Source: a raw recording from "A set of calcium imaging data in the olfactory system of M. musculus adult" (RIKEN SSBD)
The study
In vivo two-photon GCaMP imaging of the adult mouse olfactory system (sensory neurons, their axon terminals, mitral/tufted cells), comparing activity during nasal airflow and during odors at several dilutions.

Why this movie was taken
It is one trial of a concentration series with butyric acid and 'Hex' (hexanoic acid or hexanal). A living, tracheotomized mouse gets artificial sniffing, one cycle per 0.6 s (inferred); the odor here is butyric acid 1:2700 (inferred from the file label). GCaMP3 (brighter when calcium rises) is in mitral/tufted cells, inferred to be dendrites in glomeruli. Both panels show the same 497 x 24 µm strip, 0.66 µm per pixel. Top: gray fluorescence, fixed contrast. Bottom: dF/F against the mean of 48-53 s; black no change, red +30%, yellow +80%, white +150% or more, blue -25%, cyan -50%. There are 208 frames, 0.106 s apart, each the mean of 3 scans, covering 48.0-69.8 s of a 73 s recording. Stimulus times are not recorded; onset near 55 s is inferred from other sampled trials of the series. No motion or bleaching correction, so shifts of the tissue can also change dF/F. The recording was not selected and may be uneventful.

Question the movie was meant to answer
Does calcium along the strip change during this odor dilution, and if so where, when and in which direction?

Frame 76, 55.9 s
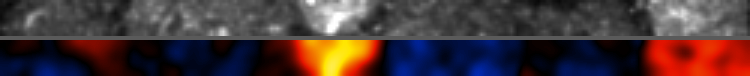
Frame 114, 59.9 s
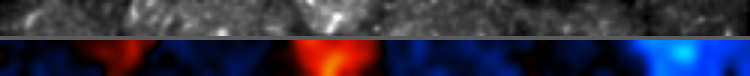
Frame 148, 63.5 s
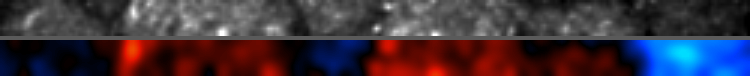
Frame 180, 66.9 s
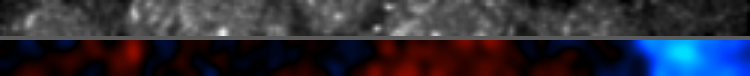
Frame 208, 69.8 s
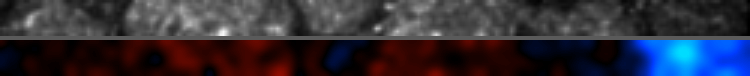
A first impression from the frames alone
One short burst is followed by lasting silence that removes the airflow response and outlasts the odor. Seen: the tuft rises about 50% at 55.0-55.5 s, falls through baseline near 56.4 s while the middle tuft is still being driven each sniff, and stays about 33% below baseline without a sniff swing to the end. Adjoining tufts keep cycling. Established: block or adaptation of sensory axons and presynaptic or local inhibition can all silence a glomerulus. Inference: the cells most sensitive to airflow are also so sensitive to this odor that one or two sniffs knock them out. The glomerulus would then report odor onset and afterward lose even its mechanical drive. My notes record the same behavior at other butyric acid dilutions but not with Hex, so it looks odor-specific. The movie cannot separate axonal silence from inhibition.

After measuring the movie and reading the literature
A strong odor silences an airflow-sensitive glomerulus
In one mouse, one relay station in the brain's smell centre flared for under a second when butyric acid arrived, then went dark and lost its visible response to plain air until filming stopped, about eight seconds after its neighbors suggest the odor ended, in three of three butyric acid trials and neither of two trials with another odor.

What these files cannot test comes first. There is no recording of the sensory axons, no drug, no dilution weak enough for a sustained response and no recovery on film. The cause below is therefore inferred; the silence is seen.

Before odor, the far-end glomerulus has the largest airflow rhythm in the strip, about 23% of its mean. When butyric acid arrives it rises about 0.2 s before the middle glomerulus in 3 of 3 trials, stays high for under a second, and in the main movie is below every pre-odor trough after 56.6 s. Its sniff rhythm then disappears into noise while the middle glomerulus follows each sniff and the rest of the strip keeps 0.80-1.36 of its swing. A test swing of 5% of the original would have been detected every time, one of 2% often not, so at least about 95% is gone. This holds in 3 of 3 butyric trials and 0 of 2 Hex trials, where the same tuft follows the sniffs throughout.

The plane was not lost: the dim residue keeps the earlier pattern and neighbors stay registered. Frame averaging cannot explain it, since the same averaging preserves the rhythm elsewhere. The excerpt does limit 'lasting' to about 8 s after apparent offset. The depth of the fall is unknown, because the two panels give about -69% and -33%.

The nearest known result is Conway et al. (PMC11633753): burst, fall below baseline and late rebound in the most sensitive glomerulus, also in sensory axons, surviving GABA-B and D2 block, and modelled as depolarization block. By analogy I favor failure of sensory-neuron output (about 65%), with depolarization block about 50%.

Several measurements pull the other way. The response did not change over a 27-fold dilution, whereas Conway's switched with concentration. Theirs lagged at strong concentration; this one leads. A second fall near 61 s, still there with the odd spot masked, shows some signal remained during odor, and that spot stayed lit during odor in 3 of 3 trials and relit later in one. Neighbors D and E dip at onset, as lateral inhibition would give, and only D rebounds in all three. Hex drove the tuft less hard, so it is an imperfect control for shutdown after strong drive.

What remains as new is narrow: in one glomerulus of one mouse, the airflow signal goes with the odor response and stays gone. GCaMP3 may miss small transients at low calcium, so the drive may be reduced rather than abolished. The likely source paper could not be read and may plot these trials.

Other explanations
1. Inhibition within the glomerulus (presynaptic GABA-B/D2 or periglomerular). About 18%. For: the tuft had just been strongly driven. Against: lasts about 8 s after offset with no sign of recovery; Conway's version survives GABA-B/D2 block; PMC8059884 finds mitral/tufted suppression often goes with reduced glutamate. Not tested here.

2. Lateral inhibition from other glomeruli. About 8%. For: D dips 21-24% and E 14-20% at odor onset in 3 of 3 butyric trials. Against: both keep cycling; D rebounds at offset in 3 of 3 while the tuft falls further. E rebounds clearly in only 1 of 3 (+0.20, against +0.01 and -0.05), so the offset argument rests on D.

3. Transduction adaptation or receptor inhibition without block. About 10%, inside the 65%. For: odor may linger in mucus. Against: adaptation of odor current alone would not obviously remove spontaneous and airflow drive.

4. Intrinsic shutdown of mitral/tufted cells. About 6%. Against: Hex drives the same tuft for 6 s and leaves only a 16-20% undershoot with the swing intact; but Hex drove it less hard (peak F about 0.35 against 0.51-0.54).

5. Focus shift, bleaching, blood flow or display. About 2-3%. Against: residual structure correlates 0.86-0.92, neighbors registered, three repeats, two odor controls. The display floor affects depth only.

An indicator limit crosses all of these: GCaMP3 may respond weakly to small transients from a low calcium level, so a reduced airflow drive could look like none.

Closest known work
NEAREST, opened: PMC11633753 (Conway et al. 2024). Same: the most sensitive glomerulus bursts, drops below baseline during strong odor and rebounds only 'long after the stimulus ends', later for stronger stimuli; seen in mitral/tufted dendrites and sensory terminals; unaffected by GABA-B/D2 block; modelled as depolarization block; also one hexyl acetate glomerulus. Differs: ethyl tiglate, GCaMP6f, switch with concentration, lagging at strong concentration, recovery shown; no test of airflow drive in the passages read. Left as new: loss of the airflow swing in the same glomerulus, continuing about 8 s past odor.

PMC8059884 (opened). Same: mitral/tufted suppression often with reduced glutamate; more concentration, more adaptation and weaker inhalation coupling. Differs: no prolonged post-odor silence in the passages read.

PMC11908152 (opened). Same: more sensitive glomeruli are more non-monotonic. Differs: attributed to bulb inhibition, not rapid adaptation.

PMC12506969 and PMC7378796 (opened): background on airflow-driven bulb activity; nothing matching in the passages read.

Tried, not available: PMC9757753 (Tadres), PMC6666444 (Lecoq, peripheral adaptation at high concentration), PMC6596515 (Wu, airflow patterns). Lecoq and Wu could contain the result.

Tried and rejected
Focus or lateral shift: residual structure correlates 0.86-0.92; tuft shifts 0.45 display px or less. Frame-image correlation at 58-61 s is lower, 0.66-0.74, as the pattern is mixed with the lit spot and burst decay; the later window recovers to 0.87-0.92. Clipping, duplicated frames: negligible.
Projection, averaging, excerpting: the strip is one plane, so axial movement is judged only from retained structure. Each frame averages 3 scans (0.106 s), about six frames per 0.6 s sniff; the same averaging keeps the swing in neighbors, in this tuft before odor, and in Hex, so it did not create the loss. Smoothing and 8-bit display did not hide a 5% swing added to the tuft trace. The excerpt ends at 69.8 s of 73 s and could hide recovery; 'lasting' means only to the end.
Bleaching: the fall takes about 1 s and other windows do not fall. Any strong odor: both Hex trials keep the swing. The second fall being only the spot: masked, it remains in 3 of 3.
Withdrawn from my first version: that the fall shows how much resting calcium airflow maintains (offset unknown); that E's behavior supports offset rebound in general (1 of 3); that strong sensitivity is shown.
Not available: a sixth file.

